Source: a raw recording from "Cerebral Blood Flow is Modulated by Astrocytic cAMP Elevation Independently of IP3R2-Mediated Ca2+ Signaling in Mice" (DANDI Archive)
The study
The authors ask whether raising cAMP in mouse cortical astrocytes, which wrap the brain's blood vessels, changes vessel diameter, and whether this needs calcium release through IP3R2. bPAC, an enzyme that makes cAMP under blue light, was expressed in astrocytes by AAV.

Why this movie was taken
It is one of many recordings of bPAC and control mice given a blue-light pulse, not chosen for what it shows. Awake male, 12 weeks, bPAC; the file's strain field names an Itpr2 mutant line, but the caption does not say whether this mouse is a knockout. Somatosensory cortex from above, one-photon macroscope. Left: albumin-mScarlet in blood plasma (vessels bright). Right: smoothed change from the first 14 s, black -5%, mid-grey none, white +5%. Bright lines on both walls mean widening, dark lines narrowing, one of each movement. Blue light 14.2 to 15.2 s; its leak may dim all vessels. Clip 0 to 89.4 s, 150 frames about 0.6 s apart, each averaging 3 raw frames (255-704 of 1600). Small sideways shifts corrected and broad brightness changes divided out; slow, even vessel brightening can come from background bleaching. Scale not recorded; astrocytes, cAMP and calcium are not visible.

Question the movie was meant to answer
Does the width of surface vessels change after the blue-light pulse and, if so, which vessels, in which direction, when and for how long?

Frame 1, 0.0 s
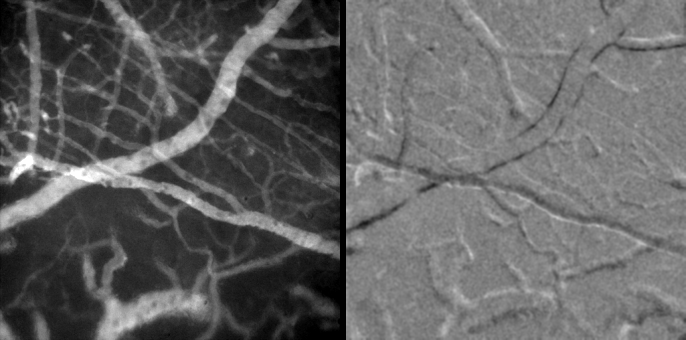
This is the surface circulation of awake mouse somatosensory cortex, outlined by albumin-mScarlet in the plasma. The broad trunk is probably a vein and the narrower vessel crossing it probably a pial artery, since mouse pial arteries often run over veins; shape alone cannot prove this. Finer branches surround them, some possibly in the overlying dura. Arterial smooth muscle sets tone and adjusts flow, while veins, with little muscle, mostly follow pressure and volume passively. Astrocyte endfeet wrap vessels inside the cortex and reach the pial surface through the glia limitans, so they could influence tone by releasing potassium, lipid messengers or adenosine. At 14.2 s, blue light should make bPAC raise astrocytic cAMP, testing whether this alters vessel width.

For now the bed is unstimulated, so any difference from the 14 s average is spontaneous. The crossing vessel has one dark and one bright wall, so it has mainly shifted sideways, probably with brain movement. Parts of the trunk are dark on both walls, suggesting slight narrowing relative to the average, but other stretches darken on one side only. Tone and position therefore already fluctuate, and a light response must exceed this and involve both walls.

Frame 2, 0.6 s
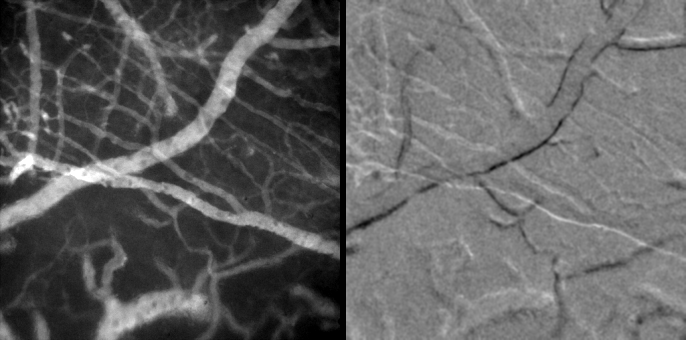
The surface circulation is still unstimulated, and neighbouring vessels are moving differently. Along the crossing vessel, the dark upper wall has faded while the lower wall stays bright. Its lumen is brighter than at 0.0 s, but its width has hardly changed, at about 1-2% above the 14 s average in both frames, so this is no sign of dilation. The trunk, the probable vein, is now 2-4% narrower than average. Its lower wall is dark along much of its length, and in the upper stretch both walls are dark, which strengthens the earlier hint of narrowing there. In the middle stretch the upper wall has lost its darkness, so displacement contributes.

Smooth muscle usually takes about a second or more to change arterial calibre noticeably, so wall changes within 0.6 s fit brain movement better, perhaps from breathing or a small body movement. Since neighbouring vessels move differently, the tissue probably deforms or tilts slightly, which sideways correction cannot remove. One-sided wall changes and a slightly under-filled vein therefore both belong to this animal's baseline.

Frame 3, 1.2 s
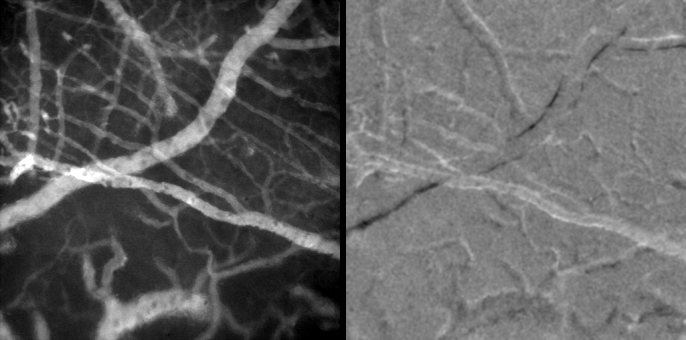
The crossing vessel, the probable artery, brightens across its lumen without clearly changing calibre. Both walls are bright along much of its length, but the lumen between them is about 5-6% brighter than average too, and a brighter lumen alone lights both edges. Its width is 0-2% above the pre-stimulus average, much as it was at 0.0 and 0.6 s, so the walls have not moved apart. More labelled plasma in the light path, a small change of focus, or an undersampled pulse could each brighten the lumen this way.

Blue light is still 13 s away, so bPAC cannot be the cause. In awake mice, arousal and vasomotion commonly alter pial artery tone, but a brightening within 0.6 s with no matching change in width argues against smooth muscle here. The trunk's narrowing is easing, to about 1% in its middle and upper stretches and 2% beyond the crossing, while its dark edge alternates between walls along its course, which still suggests bending or displacement. Dark edges on the small side branches have faded, so part of the earlier displacement has relaxed.

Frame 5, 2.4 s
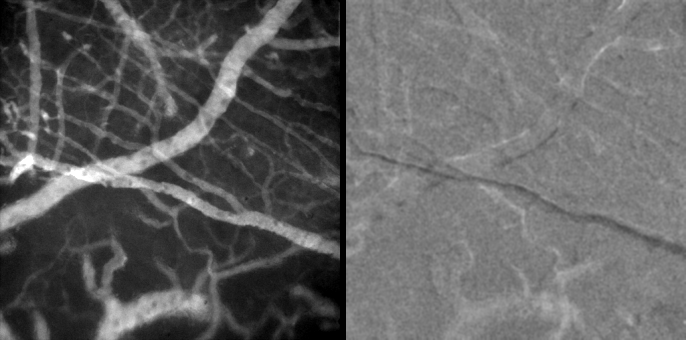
The crossing vessel, the probable artery, has dimmed across its lumen since 1.2 s, again without narrowing. The dark band runs along the upper wall and spreads into the lumen, which is now about 4-6% dimmer than average, yet the distance between its edges stays at or slightly above the pre-stimulus average. The vessel therefore holds its calibre while less labelled plasma, or a slightly different focus, contributes to the light from its core.

A swing from brighter to dimmer within about 1.2 s is fast for smooth muscle: resting vasomotion in awake mouse cortex is usually measured at 0.05-0.25 Hz, or 4-20 s per cycle (PMC12361817). Brain movement, breathing or an undersampled heartbeat is more probable. The trunk, the probable vein, behaves differently. It has widened from 2-4% below average at 0.6 s to about its average, so it seems to be refilling slowly, while its middle stretch is bright on the upper wall and dark on the lower, which is displacement. No sustained arterial calibre change is evident before stimulation.

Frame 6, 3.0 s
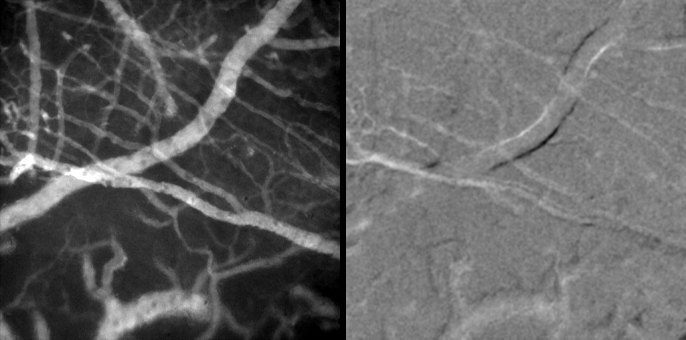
The awake cortex is still shifting beneath the window, 11 s before the light, and the trunk shows it best. Along its middle stretch the upper wall is bright and the lower wall strongly dark, a deeper version of the 2.4 s pattern, while farther up the pair is reversed. Neighbouring stretches are thus displaced in opposite directions, as expected if the tissue bends or twists; true narrowing would darken both walls of the same stretch.

The crossing vessel, the probable artery, has swung from a dark to a bright band where it crosses the trunk and beyond, in one 0.6 s step, so the dim lumen at 2.4 s did not last. Farther along, it carries only faint paired bright lines, and its width there stays within about 1-2% of average, so this is not dilation. Smooth muscle is unlikely to reverse tone this quickly, so a passing change in focus or depth, or an undersampled pulse, is likelier.

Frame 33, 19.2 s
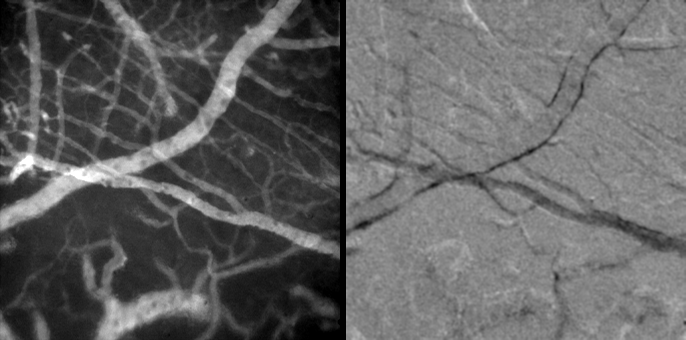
The trunk, the probable vein, began narrowing before the blue light, so bPAC cannot have started the narrower calibre it has at 19.2 s. Over this interval it first swelled, with both walls bright in places at about 6-7 s and a width 1-3% above average. It then shrank to 1-3% below average by 13.8 s and to 2-4% below by 19.2 s. Beyond the crossing both walls moved inward, which displacement cannot do; in the upper stretch, sharper focus since about 10 s probably exaggerates the paired dark lines. A change in pressure or arousal could fill and empty a vein over such seconds. In other awake mice, large draining veins lose blood at the onset of locomotion (PMC11931294), but behaviour is not recorded here.

The crossing vessel, the probable artery, was also about 2% below average by 11-14 s, the upper wall of its far stretch moving inward from about 10 s. Four seconds after the light its far stretch is still about 2% narrower, its middle within 1%, and no vessel shows sustained dilation. Its lumen brightens and dims about every 3 s, but width does not rise with brightness, so these swings are probably not changes of tone. The brief dimming around the pulse has mostly faded by 19.2 s and explains little of the remaining narrowing.

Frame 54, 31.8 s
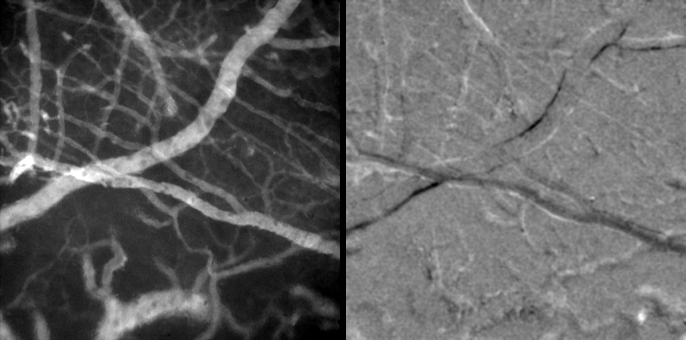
Nearly 17 s after the light ended, the surface vessels show no sustained dilation, and the trunk, the probable vein, has regained part of its width. Beyond the crossing it is now about 2% below its pre-stimulus average and elsewhere less than 1%, against 2-4% at 19.2 s, so it has probably partly refilled. Both walls of its upper stretch darkened again at 30.0 s, but only briefly. In the middle stretch the upper wall is dark and the lower faintly bright, so displacement overlies this slow change.

The crossing vessel, the probable artery, stayed about 2% narrower in its far stretch until about 25 s and has since recovered at least partly; its middle stretch is at or just above average. Its dark lumen lifted at 29.4-30.0 s and returned within 0.6 s, too fast for smooth muscle to be a likely cause. Its width does not follow these swings, so I read them as focus, position or an undersampled pulse, lying over a modest, slow constriction of the far stretch.

In neurons, currents through a cAMP-gated channel take about 10 s to halve after a brief flash of light on bPAC (PMC8522238), so astrocytic cAMP may still be raised. If so, it has not clearly reset surface tone.

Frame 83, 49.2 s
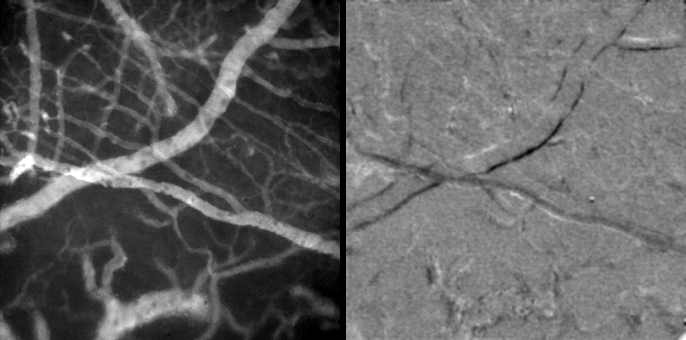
By 34 s after the light, the crossing vessel, the probable artery, has slowly widened. Its middle stretch has risen from about 1% below its pre-stimulus average just after the light to 1-2% above it during the 40s, and its far stretch has returned to average. In the stretch with the bright lower wall, that wall has moved outward while the upper wall is level or slightly outward too, so a shift in position is not the whole story. Slow relaxation of smooth muscle would fit, but this artery was 1-2% wider than average in the first 3 s as well, so the gain lies within its spontaneous range and cannot be credited to astrocytic cAMP.

The trunk, the probable vein, remains 2-3% narrower beyond the crossing and about 1% narrower in its upper stretch. As the tissue swings, its main dark edge passes from upper to lower wall, but both walls beyond the crossing stay dark, which displacement alone would not produce. A vein holding slightly less blood fits. Its lumen has regained its brightness, so residual dimming is now an unlikely explanation.

The artery's lumen goes from dark to bright and back to dark within 3 s, together with a nearby side branch for part of the swing, and without matching changes in width.

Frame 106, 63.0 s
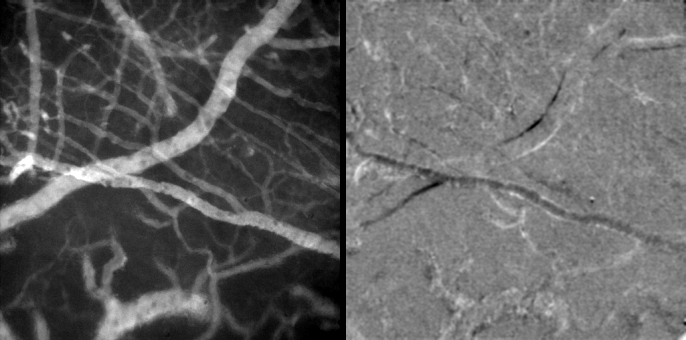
Some 48 s after the light, the probable artery is slightly wider than its pre-stimulus average, by about 2-3% in its middle stretch and 1% farther along. Most of this comes from its lower wall moving outward, with little inward movement of the upper wall to match, so slight dilation is likelier than displacement alone. The change built up over tens of seconds, as relaxing smooth muscle could do, but it barely exceeds the artery's width in the first 3 s. Blue light alone can also dilate surface arterioles in mice without light-sensitive proteins (PMC5290324), so it is not evidence for cAMP.

Its lumen swings were weak from about 48 to 60 s and have returned: dark at 60.6-61.2 s, bright at 62.4 s and dark again 0.6 s later. The vessel is no wider at the bright moment than at the dark ones, so these are not dilations. Nearby branches brightened with it while the trunk's lumen barely changed; an undersampled heartbeat, stronger in arteries, could do this, though focus at different depths could too.

The trunk, the probable vein, stays about 3% narrower beyond the crossing until 62 s and about 1% narrower elsewhere. By 63.0 s it is close to average in its middle stretch, which now pairs a dark upper with a bright lower wall.

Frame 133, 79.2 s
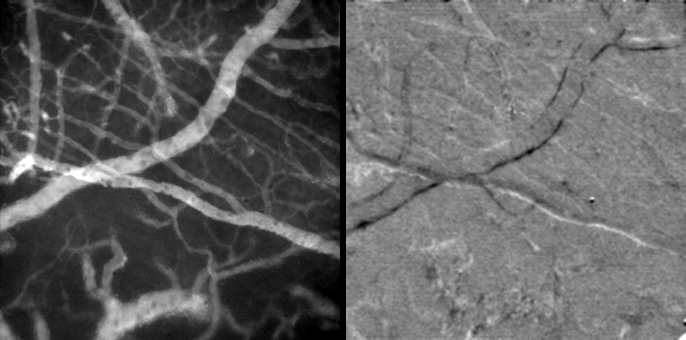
The probable artery stays about 2% wider than its pre-stimulus average, 64 s after the light, while the trunk, the probable vein, narrows again. The trunk was about 2% below average beyond the crossing near 65 s and is 3-5% below at 78.6-79.2 s, with both walls dark there and dark lines on both sides of its upper stretch too. Farther up, a dark upper and bright lower wall shortly before this was displacement, so bending tissue still sets part of the pattern. A small, passive loss of venous volume fits.

The artery's lumen went through its strongest swings of the recording, brightening at about 69 s and 74 s with a deep dark phase near 72 s, and small branches feeding into or beside it lit up with it. It then went from dark at 76.2 s to bright at 78.0 s and has since faded. Branches below it darkened as it brightened, so the shared brightening I noted at 63.0 s is not general. A heartbeat reaching vessels at different phases, or focus acting at different depths, could explain this.

Its lower wall stays bright without a steady bright upper partner. Because the upper wall has not moved inward, this looks like slight one-sided widening with some displacement. It lies close to the width at the start of the recording, so astrocytic cAMP cannot be credited.

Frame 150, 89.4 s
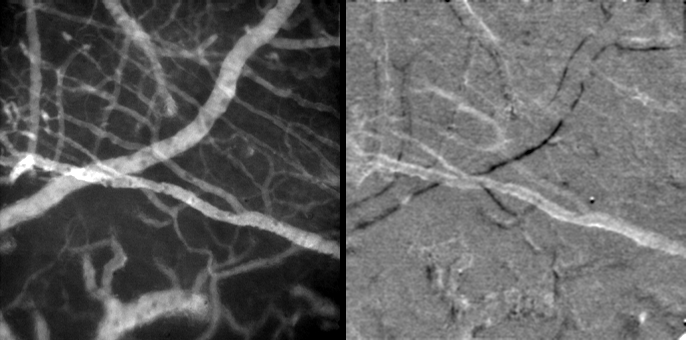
The surface circulation ends the recording, 74 s after the light, without a clear cAMP-linked change in vessel width. The crossing vessel, the probable artery, is about 2-3% wider than its pre-stimulus average, but only about 1% wider than in the first 3 s. Its lower wall stays bright throughout while the upper wall averages near neutral, so the widening is one-sided.

Its lumen brightens at 86.4 s, darkens by 87.6 s and brightens again at 89.4 s. The far stretch looks slightly narrower, not wider, at the bright moments, so this 3-4 s cycle fits an undersampled heartbeat, breathing or focus better than changing muscle tone. Some branches below move in opposite phase, so focus at different depths may contribute.

The trunk, the probable vein, is about 3-4% narrower beyond the crossing and 1-2% narrower along most of the rest. Its middle dark edge passes from lower to upper wall and back, with both walls dark at 88.2 s and little brightening opposite. Probably it holds slightly less blood; its lumen is not dimmed enough for lingering light effects to explain this. Without a control or a known Itpr2 genotype, neither cAMP nor IP3R2 can be credited or ruled out.

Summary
Smooth muscle sets the calibre of pial arteries, veins mostly follow pressure and volume, and astrocytic cAMP could act on the muscle through endfeet and the glia limitans. Here the circulation was already changing before the light. The trunk, the probable vein, swelled to 1-3% above its average width at about 6-7 s and fell to 1-3% below it by 13.8 s. The crossing vessel, the probable artery, was 1-2% above average in the first 3 s and about 2% below at 11-14 s. After the pulse the artery's far stretch stayed about 2% narrower until about 25 s. The artery then widened slowly, passing its average between about 25 and 50 s in different stretches and ending 2-3% above it, only about 1% wider than at the start. The kymograph samples the very end of the far stretch, which only returned to about average. The trunk stayed 2-4% narrower beyond the crossing and about 1% narrower elsewhere, where sharper focus exaggerates its dark edges. Displacement and fast swings in arterial lumen brightness overlie all of this.

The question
Partly. Widths change by only a few per cent, and nothing is clearly tied to the pulse. The artery is modestly narrower from before the light to about 25 s (19.2 s), then slowly wider to the end (63.0, 89.4 s). The vein is slightly narrower from before the light to the end. Both declines begin at about 8-11 s, so the light cannot have started them. The later arterial widening could be smooth muscle relaxing after astrocytic cAMP, recovery from the spontaneous dip, or an effect of blue light itself, which dilates surface arterioles in mice without light-sensitive proteins (PMC5290324). The same width measurement finds about 9% arterial widening within 10 s of the light in another bPAC mouse, so a response that size would have been seen here. In a control mouse, one vessel's width varied between about -1 and +7%, more than anything here. With one trial and no known Itpr2 genotype, neither cAMP nor IP3R2 can be credited or ruled out.

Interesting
1. The artery's lumen brightness swings roughly every 2.5-4 s, most often near 3 s. It is weak at about 48-60 s and strongest at about 68-75 s. The branch joining the artery swings with it, the trunk's lumen does not, and the artery's far stretch looks narrower when brightest. This is therefore unlikely to be dilation, and it is faster than usual resting vasomotion (0.05-0.25 Hz, PMC12361817). An undersampled heartbeat whose rate drifts, breathing or focus could explain it. I am confident of the swings, not their cause. Faster imaging with ECG and respiration recording would test it.

2. The artery ends slightly wider while the vein ends slightly narrower. Arteries gaining volume in a closed skull might press blood out of veins, or falling arousal or pressure might affect each differently. Confidence is low because both changes are close to the baseline swings. Repeated trials with sham pulses, behaviour recording and two-photon cross-sections would test it.

3. The broad vessel segment below the artery, and the blunt end of a branch above the trunk, grow steadily more speckled after about 16 s, clearly by 63.0 and 89.4 s. The pattern largely persists for 12 s, so it is neither noise nor freely flowing cells. Nearly stagnant blood whose cells slowly rearrange would fit, and a small shift of fixed texture explains only part. Another recording from this mouse shows similar speckle. Confidence is moderate; labelled red cells and line scans would measure flow.

